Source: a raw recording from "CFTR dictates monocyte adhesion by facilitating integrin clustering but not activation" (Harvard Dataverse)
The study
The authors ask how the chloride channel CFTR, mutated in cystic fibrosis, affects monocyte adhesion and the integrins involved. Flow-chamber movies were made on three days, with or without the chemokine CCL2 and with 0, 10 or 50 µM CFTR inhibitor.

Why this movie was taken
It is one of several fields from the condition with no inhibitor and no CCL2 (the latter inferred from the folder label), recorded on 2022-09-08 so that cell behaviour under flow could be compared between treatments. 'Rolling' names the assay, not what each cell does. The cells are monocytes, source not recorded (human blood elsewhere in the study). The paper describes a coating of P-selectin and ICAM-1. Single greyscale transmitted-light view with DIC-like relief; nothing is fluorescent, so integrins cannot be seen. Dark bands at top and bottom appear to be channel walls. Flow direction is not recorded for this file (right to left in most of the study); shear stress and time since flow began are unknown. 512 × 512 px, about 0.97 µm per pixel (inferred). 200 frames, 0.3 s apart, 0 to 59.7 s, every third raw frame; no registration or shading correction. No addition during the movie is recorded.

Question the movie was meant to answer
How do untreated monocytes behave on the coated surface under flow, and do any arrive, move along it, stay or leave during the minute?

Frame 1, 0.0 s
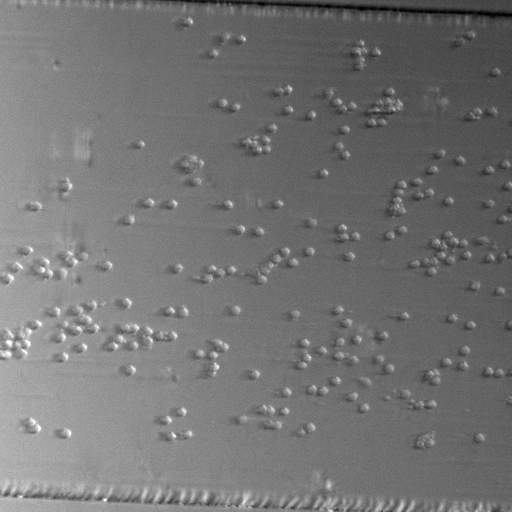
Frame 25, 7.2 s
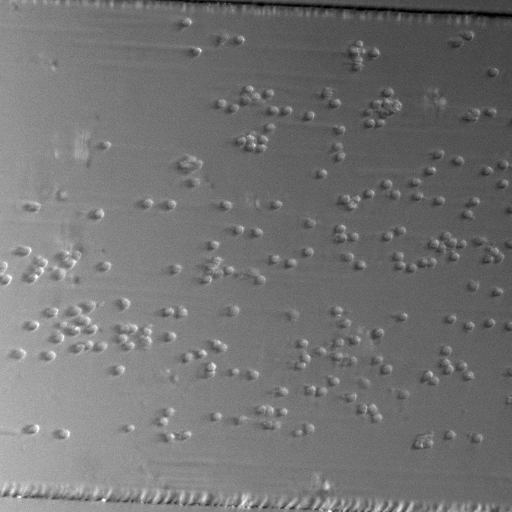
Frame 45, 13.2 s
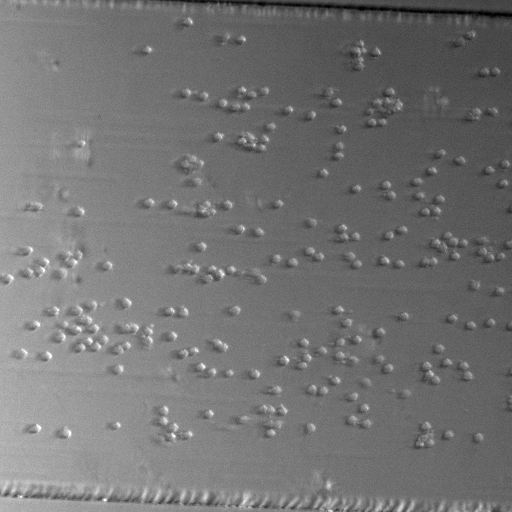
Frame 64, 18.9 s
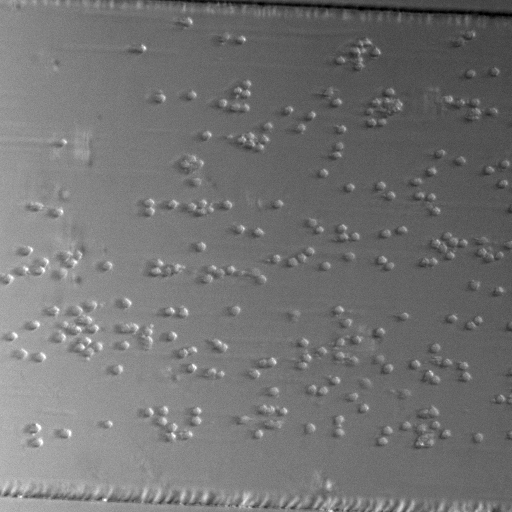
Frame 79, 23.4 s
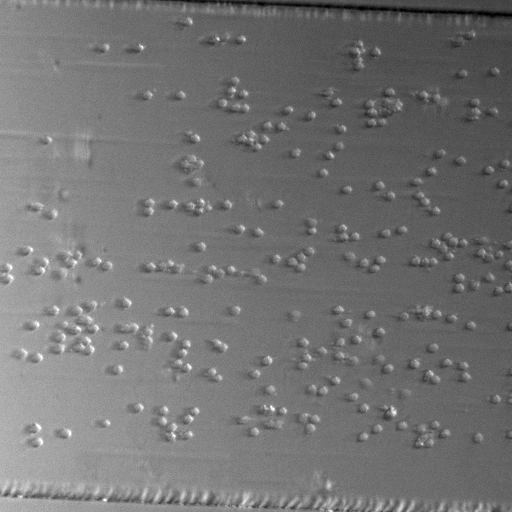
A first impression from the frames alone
One monocyte switches between slow and faster rolling for the whole minute without a visible detachment. What the frames show: in the close-ups, what looks like the same cell stays in one lane and moves roughly 75-80 µm downstream in 59.7 s. Estimated from the contact sheets, it rolls at about 3 µm/s for the first 3 s, slows to about 0.5 µm/s from about 13 to 32 s, speeds up to about 2 µm/s until about 44 s, nearly stalls until about 54 s, then returns to about 3 µm/s at the end. No clump visibly pushes it at these changes. Established knowledge: in other leukocytes, partly activated β2 integrins can slow selectin rolling without arresting the cell. Inference: slow phases of many seconds are long for the loss and renewal of a few selectin bonds alone, so the cell may be gaining and losing an intermediate integrin state without added CCL2. Patchy coating or a changing number of microvilli in contact could do the same.

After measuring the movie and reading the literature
A rolling monocyte repeatedly slows and speeds up
One white blood cell rolling on a sticky surface changed several times between slower and faster movement in a minute without visibly letting go; such uneven rolling is common in the same recordings (about half of 587 rolling cells reversed speed at least once), and its molecular cause cannot be seen.

What makes this cell slow and speed up cannot be tested here: integrins are invisible and no P-selectin-only or blocked control was available. The movement itself is confirmed. One monocyte in the upstream third, below mid-channel, travels about 78 µm in 59.7 s and is detected in 200/200 frames, with no swap in the close-ups and no step above 2.9 px. Speeds in the reader's windows are 3.9, 1.4, 0.42, 2.0, 0.73 and 2.2 µm/s. A change-point fit gives five segments, against about one when its steps are shuffled. Taking every third raw frame could hide a detachment under 0.3 s but could not create phases of 9-29 s.

Two details matter. The 32.7 s acceleration starts with a 1.7 µm step with no cell touching, though one had passed 20-30 px away just before. The last acceleration is different: a neighbour lies one diameter away from 52.5 to 57 s and a clump passes, so that change may be mechanical, against the first reader's wording. The cell's contact-free stretch holds one reversal, not three.

The behaviour is common in kind, less so in degree. Over six movies 292/587 rollers show at least one twofold speed reversal, against 5/587 after shuffling; in contact-free stretches it is 95/219. Three or more reversals, as in this cell, occur in 55/587, and in 2/58 in this movie including the cell itself. It is seen in untreated, CCL2 and inhibitor fields alike, one field for each treatment.

Other rollers do not change speed with it (r = -0.12), against a common flow change. In three denser movies cells crossing the same ground do not slow in the same places; that test recovers planted effects of 1 SD clearly and 0.5 SD in two of three movies, but not 0.3 SD. Nobody else used this cell's lane, so patchy coating is untested for it.

Neutrophils on P-selectin alone roll with strongly fluctuating speed (PMC1839892) and jump about 2 µm when tethers break (PMC8230032). Slowly changing bond, tether or microvillus number is therefore the simplest account (inference, about 65%), although published 0.1-0.16 s pauses are much shorter. P-selectin can prime beta-2 integrins without chemokine in neutrophils, so a reversible integrin brake stays possible (about 15-20%). The source paper could not be opened; its record mentions no speed switching. What remains new is only a further example, in monocytes on P-selectin with ICAM-1.

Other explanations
1. Reversible intermediate beta-2 integrin engagement (first reader), about 15-20%. For: ICAM-1 is described in the coating; P-selectin can prime beta-2 integrins in neutrophils without chemokine, locally in sub-seconds and globally in minutes. Against: switching also occurs in the CCL2 and inhibitor fields, and slowing looks gradual; neither excludes it. Untested.
2. Patchy coating, about 10%. In the three best-sampled movies cells crossing the same ground more than 3 s apart (within 4 px) do not share slow places: r = 0.009±0.036, -0.050±0.043, 0.015±0.034. Planted effects of 0.5 SD give 0.15, 0.08, 0.15 and of 1 SD 0.37, 0.30, 0.38; 0.3 SD (0.07, 0.00, 0.07) is not reliably detected, so only strong patches are made unlikely there. Mixed at 4-8 px: 0.126±0.061 at 50 µM and -0.077±0.027 at 10 µM. Main movie: 2 pairs only, and no other tracked cell within 12 px of this lane, so untested for this cell.
3. Neighbour contact as sole cause, about 5%: likely for the last acceleration, no contact at 32.7 s although a cell passed 20-30 px away just before.
4. Flow variation, about 1% (mean pairwise r 0.14 main, 0.106 NA f2, near 0 elsewhere).
5. Identity swap or tracking error, under 1% for this cell.

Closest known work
Nearest: PMC1839892 (passages opened), in silico rolling matched to in vitro neutrophil records on P-selectin. Same: irregular stop-and-go with strongly fluctuating speed. Different: neutrophils, P-selectin only, pauses about 0.1-0.16 s. Left as new: only a further example, in monocytes on P-selectin plus ICAM-1, with phases of 9-29 s; not a new kind of behaviour.
PMC8230032 (passages opened): review of neutrophil tethers; fluctuating rolling, jumps of about 2 µm on tether breakage.
PMC9692129 (passages opened): neutrophils, P-selectin with or without ICAM-1, no chemokine; ICAM-1 prolongs tether lifetime; brief tethers or firm adhesion rather than continuous rolling.
PMC8280113 (passages opened): tethers and slings stabilise leukaemic cell rolling on E-selectin.
PMC9025114 (not opened): review of selectin-induced integrin activation. PMC8487643 (tried, not open).

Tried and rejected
Stage drift: none. First template off-centre, tracks discarded. Flow pulsation rejected. Memoryless steps rejected by shuffling. Same-place slowing: no effect in three denser movies with planted-effect control; not testable for this cell. First lane search found nothing; wider lanes found cells only at 20-30 px. My earlier wording that many rollers 'did the same' was too wide: persistence is common, the target's three-reversal pattern is not (55/587). Speed spread was lowest at 50 µM inhibitor (median 95/5 ratio 2.6 against 23.7, 4.2, 13.1 in untreated fields; 0/38 with two contact-free reversals): not pursued, one field, and untreated fields differ fivefold. Linking errors in crowded fields may inflate population counts.

